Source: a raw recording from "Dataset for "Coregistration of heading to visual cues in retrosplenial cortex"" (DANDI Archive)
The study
The authors image calcium activity in mouse posterior dysgranular retrosplenial cortex, in local excitatory neurons or in incoming axons, while heading relative to visual cues changes. They ask how this cortex aligns the sense of heading with visual landmarks.

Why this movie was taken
It is one of many recordings, not selected for what it shows, and may be uneventful. An awake head-fixed male mouse (SKKS081, Emx1-Cre; TITL-GCaMP6s) stays still in space while a motor turns the round chamber, wall and floor, around it. The wall has one black cue on a noise pattern; its position was not recorded. This is the first rotation block, lit according to the protocol. Two-photon imaging; GCaMP6s in excitatory neurons brightens as calcium rises with firing. Left: fluorescence. Right: dF/F against each pixel's 25th percentile in this clip, black -18.2% to white +134.9%. Pixels 2.18 µm. 150 frames, 0.4 s apart, 0 to 59.6 s, assuming 10 raw frames/s (the file states about 20). Heading starts at 208°; full turns end at 11.8, 23.4, 36.0 and 47.6 s. Each frame averages four raw frames; only the central field is shown. Sideways motion was corrected; focus shifts remain and can change the whole field suddenly. Bleaching was not corrected.

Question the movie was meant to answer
Does the activity of individual retrosplenial neurons vary with heading relative to the chamber, and is any such pattern repeated from turn to turn?

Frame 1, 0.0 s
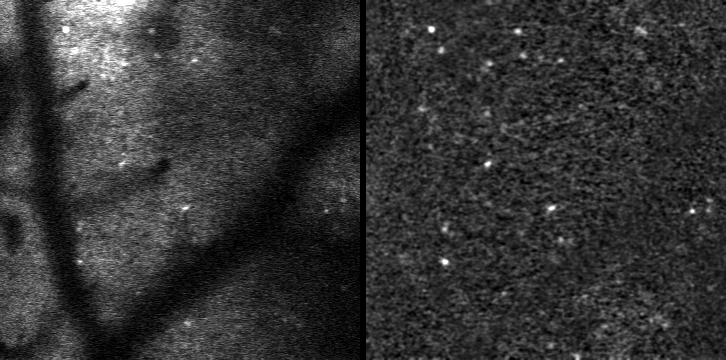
This is a patch of mouse posterior dysgranular retrosplenial cortex, where excitatory neurons carrying GCaMP6s sit in a dense mesh of their own dendrites and axons. Spiking opens voltage-gated calcium channels; calcium binds the sensor, and fluorescence rises quickly and fades over about a second or more, so each signal trails the firing. Two large blood vessels converge on a junction and stay dark because plasma and blood cells lack GCaMP and haemoglobin absorbs light; neurons beneath them are largely hidden.

In other work, this cortex receives both visual input and head-direction signals, and some of its cells fire at particular headings relative to landmarks. Here the mouse stays still while the walls and floor turn, so vestibular signals of head turning should be minimal and visual cues should dominate, although movement or arousal could still drive cells.

At the starting heading of 208°, activity is sparse. A dozen or so compact spots, probably cell bodies, stand above their own low level, the strongest scattered through the tissue between the vessels and beside them, while most of the neuropil stays near baseline. One moment cannot show tuning; these cells become candidates only if they brighten again near this heading on later turns.

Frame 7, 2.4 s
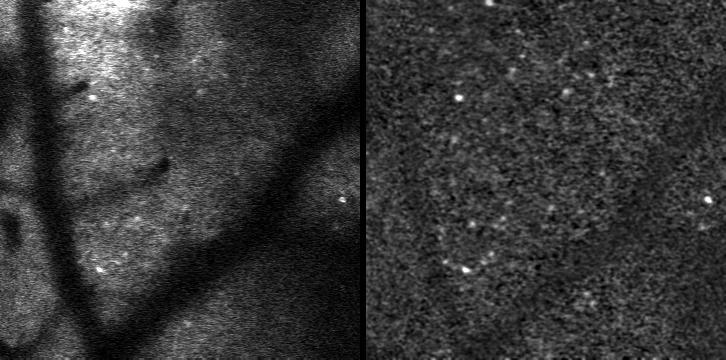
The active set of neurons turns over while the chamber sweeps through almost 80° (about a fifth of a turn). Many cells that were bright at the start fade over 1 to 2 s, as expected when firing stops or slows and GCaMP6s gives up its calcium. One between the vessels brightens again at 0.8 s before fading, probably from another burst of spikes.

Other neurons take over at staggered times. A cell by the short vessel branch switches on at 0.8 s and is still bright, one lower in the tissue lights at 1.2 s and has dropped to about half by now, one near the vessel junction rises by 1.6 s and holds, and one across the large oblique vessel has only just fired. Rises fit within a frame or two, while decays take longer.

The neuropil rises only gently, by about 5%, while individual cells change at different times, so a single arousal or focus change cannot explain the sequence. It could reflect different preferred headings or irregular spontaneous firing; only the next turn can begin to separate them.

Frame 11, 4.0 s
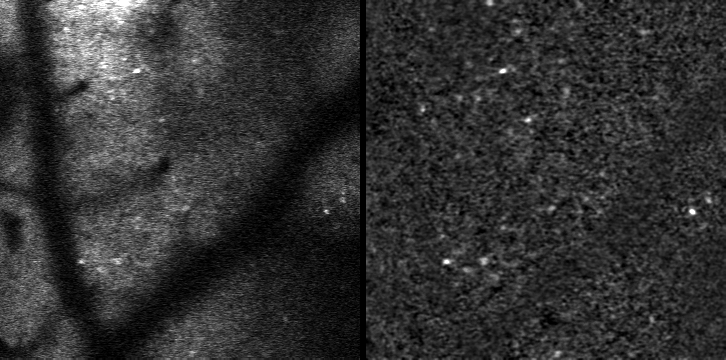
Activity keeps passing between small sets of neurons as the chamber turns through roughly another 50°, to about a third of the first turn. The cell by the short vessel branch fades gradually, to less than half by 4.0 s, as GCaMP6s should after spiking stops. The one near the vessel junction stays bright until 3.2 s. That longer signal probably means continued spiking, since decay alone should have dimmed it.

Neighbouring cells fire at different times. Between the vessels, one cell lights at 2.8 s and fades while the cell beside it switches on at 3.6 s and stays bright. Across the oblique vessel, the cell that had just fired dims from 3.6 s, and a neighbour appears at 4.0 s. Handoffs this close together are hard to explain by shared neuropil signal or a focus shift, and suggest that adjacent cells receive different inputs or cross threshold at different moments.

Several lower cells do brighten together around 2.8 to 3.2 s, so some shared drive is possible. Whether any of this follows heading still awaits a second turn.

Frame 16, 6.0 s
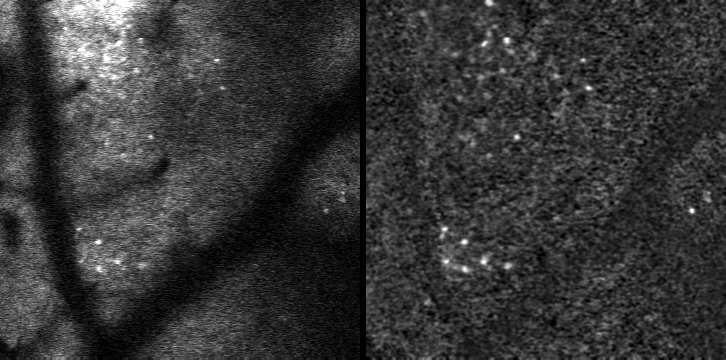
More neurons fire together at the end of this interval, as the chamber passes half of its first turn. Until 5.2 s the handoff stays sparse: the cell across the oblique vessel that appeared at 4.0 s holds near its peak through about 5.6 s, probably by continued spiking, and an upper cell between the vessels fades as others appear at 4.8 and 5.2 s.

From 5.6 s, several upper cells light within a frame or two. Near the vessel junction, where one cell had dominated, about six neighbours are bright by 6.0 s. The neuropil also rises faintly, leaving the oblique vessel darker by contrast, which suggests more synaptic or dendritic activity in the network.

Shared visual input at this heading could recruit such a group, but so could arousal or a small movement. A focus shift is less likely, because the vessels look unchanged and the cell across the oblique vessel begins to dim meanwhile. The junction group is a useful test: heading tuning predicts its return near 17 to 18 s.

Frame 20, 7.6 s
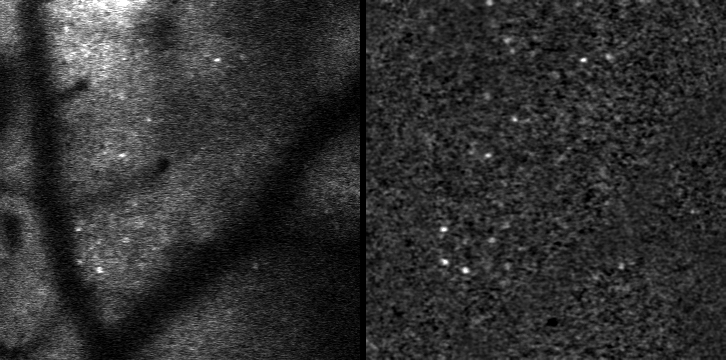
The coordinated burst peaks and then breaks up while the chamber turns through about another 50°, to nearly two-thirds of the first turn. At 6.4 s more neurons join: a pair just above the thin mid-field vessel lights within one frame, as does another cell between the vessels above the junction group. Four small upper sites, scattered beside and beyond the short vessel branch, also peak at 6.0 to 6.4 s, one of them weakly. The neuropil is at its brightest then, probably from summed dendritic and axonal calcium. It falls back by 7.6 s, when the oblique vessel no longer stands out against it.

The junction group does not behave as one unit. Several members fade between 6.8 and 7.6 s and the late joiner dims only after 7.2 s, while two near the vessel edge stay bright and a third brightens again, probably from renewed spiking. An upper cell likewise fades as its neighbour fires.

A brief shared drive, visual or arousal-related, with cell-specific inputs setting each duration would fit this, and argues against a focus shift. Return of these cells near 18 to 19 s would favour heading.

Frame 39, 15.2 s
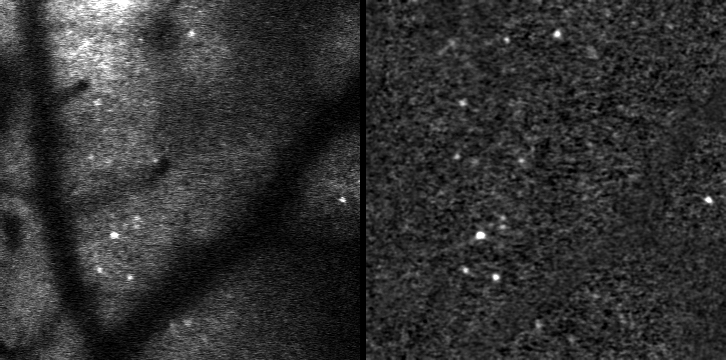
The network goes quiet, then some of the same neurons fire again as the chamber completes its first turn at 11.8 s and goes about 110° into its second. By 8.8 s the burst is over and most cells are near baseline. By 10.0 s an upper cell and a pair between the vessels are strongly active. Neighbours join the pair from about 10.4 s, and all are weak or silent by 12.8 s.

The first comparison between turns is now possible: 13.4 to 15.0 s revisits the headings of 1.6 to 3.2 s. Three neurons that fired then return. One sits across the oblique vessel and two near the vessel junction, all bright by 14.0 s. Return of the same cells at the same headings favours heading-related input. However, one of the junction pair was also bright at 7.6 s, about 120° away in heading, so it is not narrowly tuned to a single heading.

A new neuron between the vessels switches on within one frame at 14.8 s and is now the strongest in the field, although it was silent at this heading on the first turn. Broad tuning, several preferred headings or spontaneous firing therefore remain possible.

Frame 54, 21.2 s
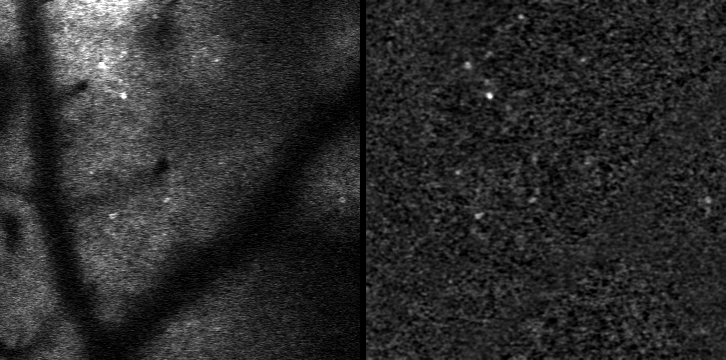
The network partly repeats its first-turn sequence as the chamber turns from about 110° to 295° into its second turn. The neuron that switched on at 14.8 s stays at its peak through 17.6 s, probably by continued spiking, and has decayed by 18.4 s. A cell across the oblique vessel also stays bright past 17.2 s and glows again at 20.0 s. It is the one that fired from 2.4 s on the first turn; its neighbour, which fired at 4.0 to 5.6 s, stays silent this time.

The predicted return of the junction group is weak: several neighbours are only modestly active at 17.2 s. Three of the four small upper sites from the first burst do return, however, rising together at 17.6 s and peaking by 18.0 s, within about 20° of their first-turn headings. The fourth barely responds. Many other upper cells fire then too, and most fade by 19.2 to 20.0 s, much like the earlier lull. Two upper cells have become active by 21.2 s.

This timing favours a heading-linked component, now visible in particular cells as well as in the population, but two turns are few and coincident arousal could still contribute.

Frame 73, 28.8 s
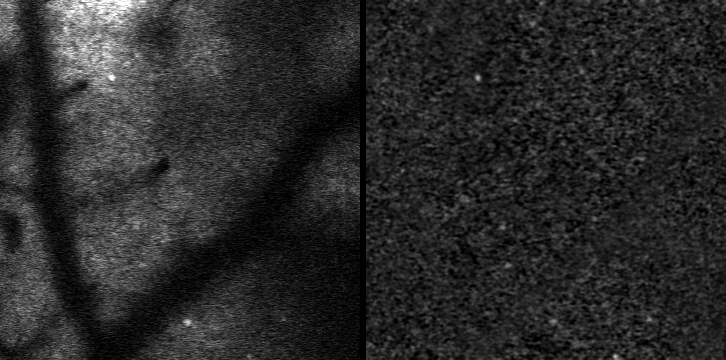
The strongest return so far comes as the second turn ends. A pair between the vessels becomes bright by 22.4 s (about 330°). The member farther from the junction is the same neuron that fired late in the first turn, beginning near the same heading, about 285°. Its partner is different: it is the cell that fired from 14.8 to 17.6 s, while the first-turn partner rises only weakly. The first member has nearly faded by 23.6 s and the other by 24.8 s. The first is the best candidate for heading-related firing so far, and the exchange of partners shows that adjacent cells receive partly separate inputs.

Other cells fit less well. A neuron just across the oblique vessel is active from 22.0 s through the turn's end, weakens around 26.4 s, brightens again by 28.0 s and is falling at 28.8 s, so it fires at widely separated headings, probably in renewed bursts.

As the third turn reaches about 160°, different cells light at 24.8 and 26.4 s, then activity thins to one conspicuous upper cell by 28.8 s. The three neurons that fired near these headings on turns one and two stay silent, so that repetition is not reliable, perhaps because attention or arousal varies between turns.

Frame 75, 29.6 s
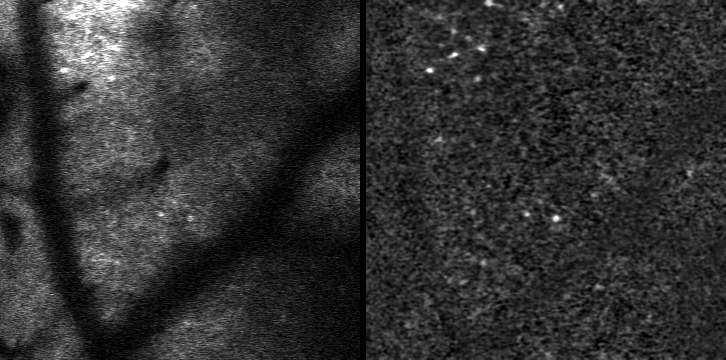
Several neurons fire almost together as the third turn reaches its halfway point, about 175°. At 29.2 s the network is still sparse, with one upper cell active and only faint signals above it. By 29.6 s a cell by the short vessel branch, several upper neighbours and a pair in the lower tissue between the vessels have brightened, the largest single-frame recruitment so far. The earlier upper cell dims meanwhile, so they are not simply copying one shared signal.

The cell by the short branch and the nearest upper site are the same ones that fired at 6.4 and 17.6 s, each time within about 20° of this heading. A third recurrence strengthens the case for a heading-linked response, perhaps to visual input from part of the wall. Faint threads run between the upper sites, so some may be processes of a shared neuron. The junction group stays weak, so membership varies.

A cell across the oblique vessel is low as the burst appears. It had been fading since about 28.4 s, at a rate GCaMP6s decay can explain, and the vessels and quiet tissue look unchanged, so a firing pause fits better than a focus shift.

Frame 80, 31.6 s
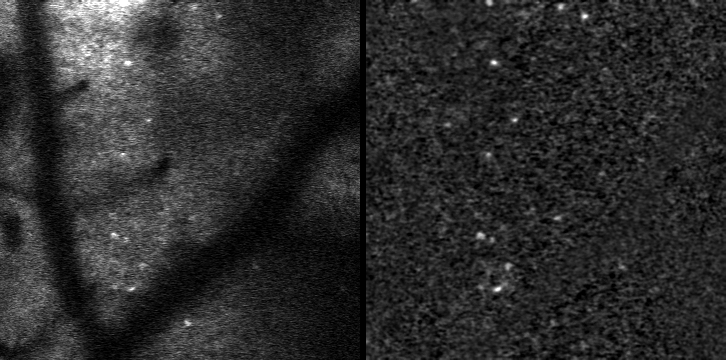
Activity passes from the upper cells toward the vessel junction as the third turn goes from about 175° to 230°. The upper cells fade gradually by 31.2 s, as expected when firing stops. In the pair in the lower tissue, one member fades by 30.4 s while the other brightens further, holds through 30.8 s and is down to half by 31.6 s, probably because it fired longer. A mid-field cell flashes at 30.4 s, and an upper cell is still rising at 31.6 s.

Neurons near the junction join in stages from 30.0 s, with different members strongest at 31.2 and 31.6 s. Two of them belonged to the first-turn junction group and fire again at overlapping headings, but the brightest did not. One of the brightest, which comes on at 31.2 s, is the neuron between the vessels that fired from 14.8 s and again at 22.4 s, so it has now been active at widely separated headings.

The cell across the oblique vessel brightens again within one frame at 30.8 s, consistent with renewed firing after a pause. The surrounding tissue does not change, so refocusing is not needed to explain it.

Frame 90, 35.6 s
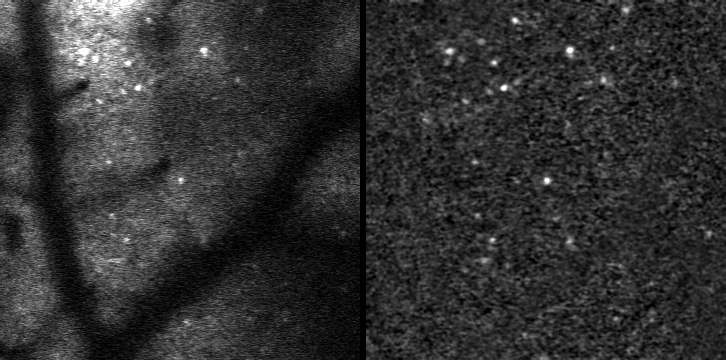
A compact group between the vessels provides the clearest turn-to-turn comparison as the third turn goes from about 230° to 350°. Two of its neurons are strong by 32.4 s (about 250°), and a third beside the lower one becomes prominent from 33.6 s. The lower cell dims by 34.8 s while this neighbour stays bright. By 35.6 s the lower cell is near baseline, while the upper one and the neighbour are fading. Signals lasting more than 2 s probably reflect continued spiking.

The upper neuron is the same one that fired late in turns one and two, so a third appearance favours heading-linked firing. Its partners vary: the neighbour accompanied it on turn one, the lower cell on turn two, and both do now. Firing begins about 40° earlier than before, which implies broad or variable tuning.

From 34.4 s other cells join, including one near the tip of the thin mid-field vessel that is still active at 35.6 s. Upper cells exchange activity as the group falls. This mixture of rises and falls argues against a focus shift or uniform arousal, though arousal could still influence how many cells join.

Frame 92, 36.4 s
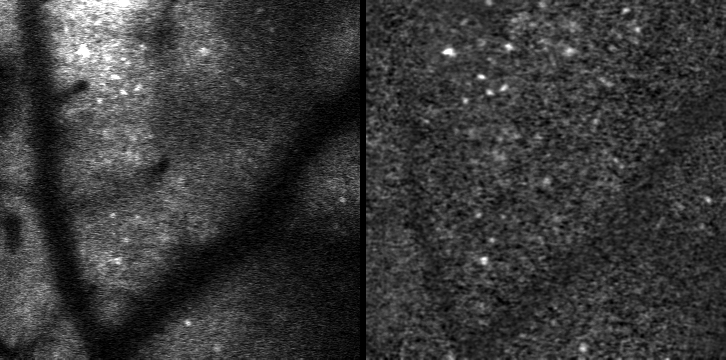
A different set of neurons appears within one frame as the third turn ends and the fourth begins. Through 36.0 s the earlier pattern mostly persists: the cell near the tip of the thin mid-field vessel stays bright while several upper cells weaken. By 36.4 s that mid-field cell is down to about half, two upper neurons have lit beside a fading neighbour, and a cell between the large vessels has strengthened. The neuropil rises too, by about 9% over the last 0.8 s and nearly to its level in the first-turn burst, so the dark vessels stand out more.

New firing with summed dendritic and axonal calcium explains this best. The mid-field cell fades at a rate GCaMP6s decay allows, and the vessels and the texture of quiet tissue do not change, so there is no sign of a focus shift. A wide surge this far from mid-turn headings suggests that network-wide drive, perhaps arousal, does not depend on one part of the wall. Heading remains possible if the set recurs around 47.6 s.

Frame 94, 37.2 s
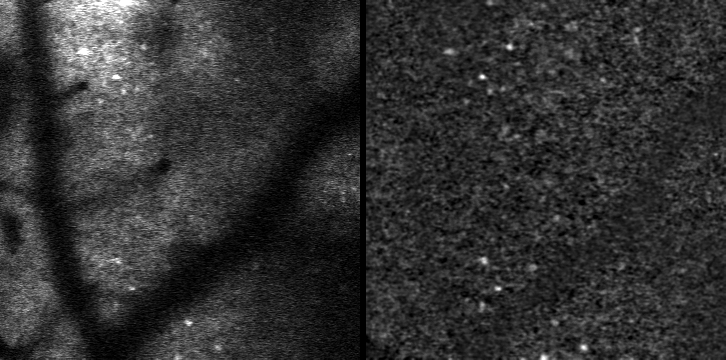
The network thins again as the fourth turn reaches about 40°, with activity moving from the upper tissue toward the vessel junction. The upper neurons that lit around the turn's start do not switch off together: one of the small cluster weakens by 36.8 s, while its neighbour and the brightest cell above and beside the short vessel branch fade by 37.2 s. Two others stay bright, probably through continued spiking. The neuropil signal also drops, consistent with less dendritic and axonal calcium.

This staggered fading over about 0.8 s is what GCaMP6s decay predicts, which supports the set at 36.4 s being real firing.

By 37.2 s two neurons just above the junction brighten. Across the oblique vessel, one cell peaks at 36.8 s and dims as another appears. The stronger junction neuron also fired early in turns two and three, at 12.4 to 13.2 s and around 24 s, so its return favours heading-linked input, although it fired near 230° on the third turn as well.

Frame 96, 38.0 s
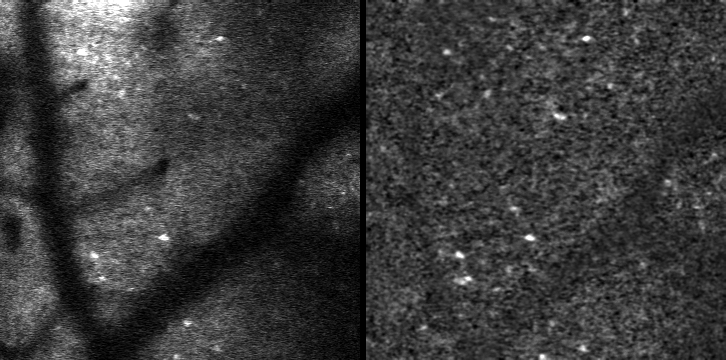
A new set of neurons fires almost together as the fourth turn goes from about 40° to 60°, after a brief lull. At 37.6 s most signals are weak, except one junction neuron that stays bright. By 38.0 s two neurons in the upper tissue, a strong one in the lower tissue between the large vessels and several left of the earlier junction pair have lit, nearly all within one frame, while the lasting junction neuron drops to about half. Nearby neurons therefore swap activity again, probably through different inputs.

The neuropil rises through 37.6 and 38.0 s to about the level of the largest earlier surges, which suggests that a wide part of the network is depolarised at once. The vessel edges and quiet tissue stay unchanged, so this is better read as firing than as refocusing.

One of the newly lit junction neurons also fired at 25.2 to 27.2 s, near the same heading on turn three. The neurons that fired here on turns one and two do not dominate, so the evidence for tuning rests on single cells rather than on the group.

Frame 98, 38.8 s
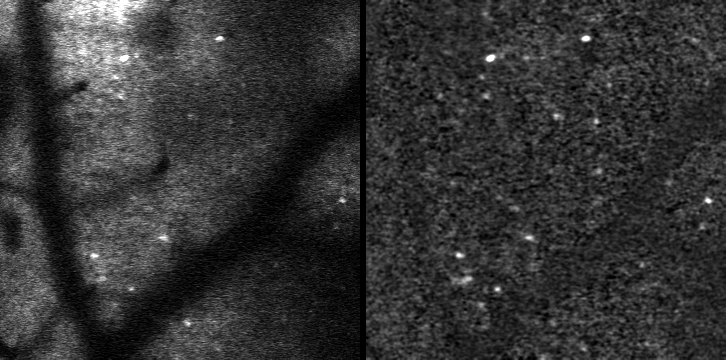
Activity extends from the junction group to a few widely separated neurons as the fourth turn goes from about 60° to 85°. An upper neuron beyond the short vessel branch lights by 38.4 s and holds at 38.8 s, probably from continued spiking, while another farther up stays bright throughout. The strong cell in the lower tissue between the large vessels peaks at 38.4 s, then dims. Near the junction, one neuron persists and its neighbours weaken, while the neuron that had dropped at 38.0 s brightens again from 38.4 s, probably with renewed spikes. The group again does not act as a unit.

A cell across the oblique vessel begins to rise at 38.4 s and is bright at 38.8 s. It is the same neuron that fired at these headings on turns one and two, about 80 to 85° past the start, which favours a heading-linked input. It was silent here on turn three, so the response is not reliable on every pass. The thin mid-field vessel and surrounding tissue look unchanged, so refocusing is unlikely to have produced the signal.

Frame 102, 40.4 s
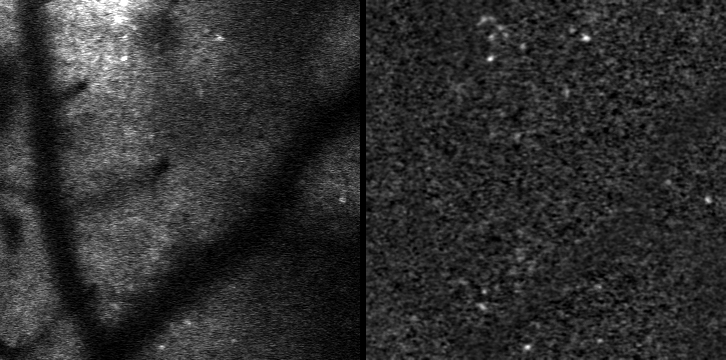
Firing drains from the lower tissue and continues in a few upper neurons as the fourth turn goes from about 85° to 135°. The junction group and the strong cell between the large vessels dim by 39.2 s. That cell and a close neighbour leave a faint tail until 40.0 s, as expected when spiking slows and GCaMP6s releases calcium. The upper neuron beyond the short vessel branch outlasts them, then weakens from 40.0 s, while small neighbours above it light at 39.6 to 40.0 s, another local handoff.

The cell across the oblique vessel dips to about half at 39.6 s and recovers by 40.4 s, and the farther upper neuron dips slightly at the same moment. Other bright cells do not dip and the quiet tissue is unchanged, so renewed bursts explain this better than a focus shift. A third cell, also across the vessel, comes on at 39.2 s, peaks at 40.0 s and is still active at 40.4 s.

Activity was also sparse near these headings on turn three, but not on turn one, when many cells were active. This gives little support for a repeated population lull; the next test is a burst near 42 s.

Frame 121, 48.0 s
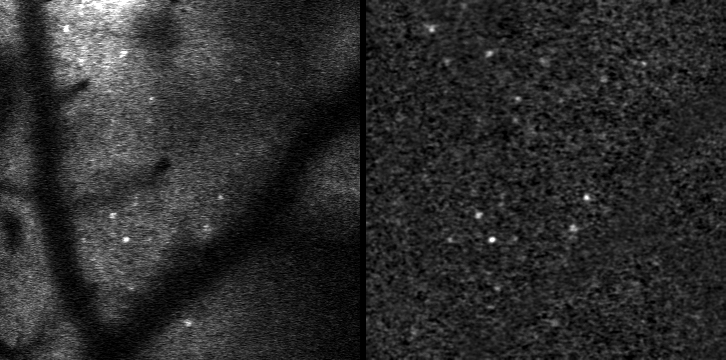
Several neurons between the vessels fire in succession as the fourth turn goes from about 135° through its end to 10° into the fifth. One close below the thin mid-field vessel is strong by 41.6 s (about 170°), stays bright through 46.0 s and is down to half by 46.8 s. It had been almost silent on earlier turns. A neuron nearer the junction, the partner seen on turns one and three, comes on at 44.8 s and is still strong at 48.0 s. Beside it, the neuron that fired late in each of the three earlier turns rises from 44.8 s and peaks at 47.2 s, a fourth appearance near the turn's end. Signals this long imply continued spiking, and opposite changes in close neighbours argue against refocusing. Timing still varies by tens of degrees.

The predicted burst near 42 s is modest in cell number, but three of the four small upper sites fire together at 42.4 s (about 190°), their fourth return, and are mostly quiet by 44.8 s. Near 46.8 s more scattered neurons join, including a close pair beside the oblique vessel that then weakens. At the starting heading only a few upper cells are active, so the abrupt recruitment at 36.4 s is not clearly repeated.

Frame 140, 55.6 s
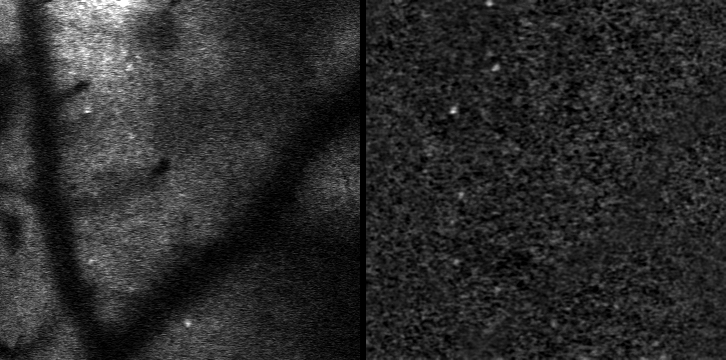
The network thins, then fires more widely again as the fifth turn goes from about 10° to 225°. The long-lasting neurons between the vessels fade to about half by 49.2 s and then further, and a neighbour takes over and stays weakly active until 52.0 s. Activity is faint at 50.4 s (about 85°), but several upper cells and one across the oblique vessel are active by 52.0 s.

One of those neurons, the one nearer the junction, fires again from 52.4 to 54.0 s (about 150 to 180°) and is nearly off by 54.4 s. Having also fired at the turn's start, it is not narrowly tuned.

By 54.4 s (about 190°) an upper neuron is intensely active, decaying to half by 55.6 s, and several cells above the junction are lit. The four small upper sites rise again at 54.0 to 54.4 s, more weakly than before but at the same headings, so particular cells have now repeated on all five turns, though not every one on every turn. A cell across the oblique vessel is dim during this burst and returns by 55.6 s. It had been fading for more than a second beforehand while the tissue stayed unchanged, which fits a firing pause.

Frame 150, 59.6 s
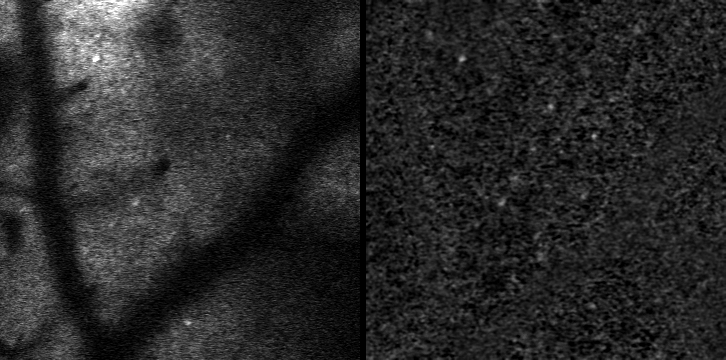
The network fires one more brief burst, then settles as the fifth turn runs from about 225° to its end. By 56.4 s an upper neuron and one beside the tip of the thin mid-field vessel are strong; at 56.8 s more upper cells join, and the neuropil is slightly raised, but most are weak or silent by 57.6 s. The vessel-tip cell fades over about 1.2 s, as GCaMP6s decay predicts. The cell across the oblique vessel stays at an intermediate level during the burst, dips at 57.2 s and is bright from 57.6 to 58.8 s, so it is not simply opposed to the network, and nothing in the vessels or tissue indicates refocusing.

Another neuron between the large vessels is strong at 58.4 s, then decays to less than half by 59.6 s while a neighbour appears. The neuron that had fired near the end of each earlier turn stays silent this time.

Across five turns, a minority of cells repeat with heading, most clearly the small upper sites near mid-turn, probably through visual input. Other membership and timing vary, and movement or arousal is not excluded. Firm single-cell tuning would need traces averaged over more turns.

